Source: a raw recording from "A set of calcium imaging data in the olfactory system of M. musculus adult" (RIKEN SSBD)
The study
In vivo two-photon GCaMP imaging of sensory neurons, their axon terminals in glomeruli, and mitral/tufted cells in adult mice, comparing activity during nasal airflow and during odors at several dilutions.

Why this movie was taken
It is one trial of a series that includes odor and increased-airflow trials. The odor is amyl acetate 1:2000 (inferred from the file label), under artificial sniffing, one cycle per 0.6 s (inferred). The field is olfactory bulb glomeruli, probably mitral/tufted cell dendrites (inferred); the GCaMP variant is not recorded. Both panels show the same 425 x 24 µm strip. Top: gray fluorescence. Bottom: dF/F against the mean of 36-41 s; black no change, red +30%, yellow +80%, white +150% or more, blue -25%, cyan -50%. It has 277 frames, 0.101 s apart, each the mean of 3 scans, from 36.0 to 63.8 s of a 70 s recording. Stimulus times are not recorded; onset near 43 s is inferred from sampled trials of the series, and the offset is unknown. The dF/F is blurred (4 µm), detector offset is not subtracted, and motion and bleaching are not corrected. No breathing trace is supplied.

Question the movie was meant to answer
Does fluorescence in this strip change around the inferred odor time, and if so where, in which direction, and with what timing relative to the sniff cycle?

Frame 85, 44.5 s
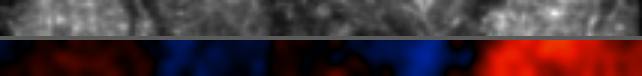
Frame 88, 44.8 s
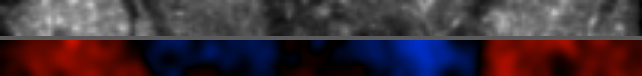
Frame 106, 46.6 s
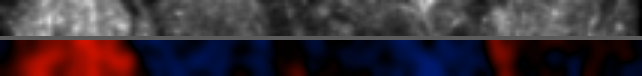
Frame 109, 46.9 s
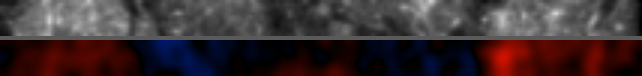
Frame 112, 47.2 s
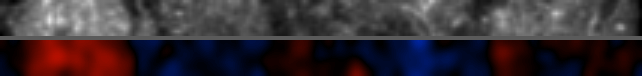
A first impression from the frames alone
Odor-period silencing of ongoing airflow rhythm in one glomerulus, with later release. Seen: this territory pulses before onset, then sits about 4% below its mean with hardly any sniff rhythm from about 44 to 55 s. It returns to its mean near 55.9 s and reaches about +8% at 57.7 s. The first glomerulus is raised over nearly the same interval and the border between them is sharp. Known: inhibitory interneurons link glomeruli. Inference: odor recruits lateral inhibition that removes an airflow signal, which would raise contrast between odor and mechanical input. Loss of the rhythm is stronger evidence than the small drop in mean.

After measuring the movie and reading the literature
Odor quiets one glomerulus's airflow-linked rhythm
In one recording from a mouse's smell center, one of the relay units that flicker with each puff of air through the nose lost about two thirds of that flicker during the probable odor period and then regained it, whereas in a second recording stronger airflow made the same unit flicker more.

What could not be tested comes first: there was no blank trial, no second odor trial and no sensory-terminal recording. What follows is one glomerulus in one odor trial, with one airflow trial for contrast.

Glomeruli are the relay units where sensory axons meet mitral and tufted dendrites, and many pulse with each sniff without presented odor. The first reader proposed that one loses this pulse during odor through lateral inhibition.

The observation holds. In the territory right of the first dark gap, sniff-frequency amplitude was 0.042 before the presumed odor, 0.014-0.015 during it and 0.042 afterwards. All ten bins across it weakened, seven to below half of both flanking periods; none of 51 bins elsewhere did so. About a third of the rhythm remains, so this is attenuation, not abolition. The low state lasted 8.7 s of window centres; no other region of either movie stayed as low for more than 1.6 s. The mean fell 5-7%, but baseline wander is of similar size, so the rhythm is the stronger evidence.

Airflow had not stopped: the other five regions kept or strengthened their rhythm. Unprocessed gray values and the colour panel give the same ratio, averaging leaves six samples per cycle, and lateral motion was at most 0.3 pixel. In the airflow movie the same territory doubled its rhythm.

Some measurements speak against an odor cause. Two other glomeruli had short quiet spells after the odor period, this one had weak single cycles before it, and its slow trace already ran opposite to the left glomerulus before the stimulus. A spontaneous pause is therefore unlikely (about 0.10) but not excluded.

The mechanism is open. The pulse due near 43.25 s is nearly missing, in the cycle in which the right-hand glomeruli surge. The left glomerulus becomes strongly active only near 44.1 s and stays raised after recovery, so it is a poor sole driver. Inhibition from the other excited glomeruli remains possible. So does reduced input: suppressed mitral/tufted calcium nearly always came with reduced glutamate in PMC8059884. I lean slightly to reduced input, 0.45 against 0.35. Sensory terminals of this glomerulus imaged with this odor would help to decide.

In print, odor suppression of mitral/tufted activity and airflow responses are both established, and glomeruli that signal odor by decreasing are described. What remains possibly new is the sniff-resolved loss in an airflow-enhanced glomerulus. The probable source paper (Iwata et al. 2017) could not be opened and its Figure 4E-G may plot these data. I class this as a new case of a known kind.

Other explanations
(1) Reduced input, including odorant inhibition in the nose: for, immediate onset and; against, untested here. About 0.45.
(2) Interglomerular inhibition (reader's reading): for, other regions surge as the loss begins; against, G1 is late and the strip beside G2 keeps its rhythm; untested. About 0.35.
(3) Spontaneous quiet period or state change: for, G1 and G5 show quiet spells after the odor period, G2 has weak single cycles before it, G2's baseline drifts, and G1 and G2 slow traces anticorrelate even before the stimulus (r=-0.69, -0.59; few independent samples); only about 30 s of non-stimulus data exist. Against, longest other run 1.6 s versus 8.7 s in G2, with onset on the odor cycle. About 0.10.
(4) Stopped or altered airflow: against, rhythm persists or grows in the other five regions. About 0.02.
(5) Motion, focus, bleaching, averaging or display: about 0.03. Three-scan averaging leaves six samples per cycle in all epochs; smoothing and fixed contrast do not change between epochs; the excerpt covers both sides of the event. Small axial motion cannot be fully excluded.
(6) Frequency or phase shift rather than loss: against, 1.4-1.95 Hz searched and total SD fell from 0.047-0.062 to 0.019-0.027. About 0.02.

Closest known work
Nearest: PMC8059884 (opened in passages): odors suppress mitral/tufted calcium signals, nearly always with reduced glutamate. Same sign and cell class (cell class here inferred). Left as possibly new: sniff-resolved loss of a rhythm in a glomerulus that increased airflow enhances.
PMC13116878 (opened in passages): cites airflow responses in about 50% of sensory-axon glomeruli and mitral dendrites of about 80%, and 'Inhibited-glomeruli' that report odor by a graded decrease in basal activity. Closest concept; no sniff-resolved loss in passages read.
PMC6597857 (opened in passages): artificial inhalation, two-photon GCaMP; cites odor-evoked suppression in about a third of mitral/tufted cells (including Economo et al. 2016); clean-air responses in 9.5% of superficial tufted and no mitral cells.
PMC11908152 (opened in passages): mitral/tufted glomeruli excited or suppressed, suppression scaling with excitation.
PMC7335155 (opened in passages): odor antagonism in sensory neurons; cites Inagaki et al. 2020 on inhibition in sensory neurons in vivo (not available).
PMC4863144 (opened in passages): cholinergic change of glomerular responses; not close.
PMC3027679 (abstract listing only): nasal flow reshapes odor responses in rat.

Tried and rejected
Not runnable: blank trial, second odor trial, sensory terminals, inhibition block. Rejected: global loss of airflow; duplicated frames, saturation, lateral motion; gamma or colour-map effect; frequency shift. Not favored: G1 as sole driver. Equally long spontaneous silence was not found, but shorter quiet spells were, in other glomeruli. G4 is not a second case: its mean falls about 15% but starts before odor and its rhythm stays. Ten literature searches did not reach the source paper.

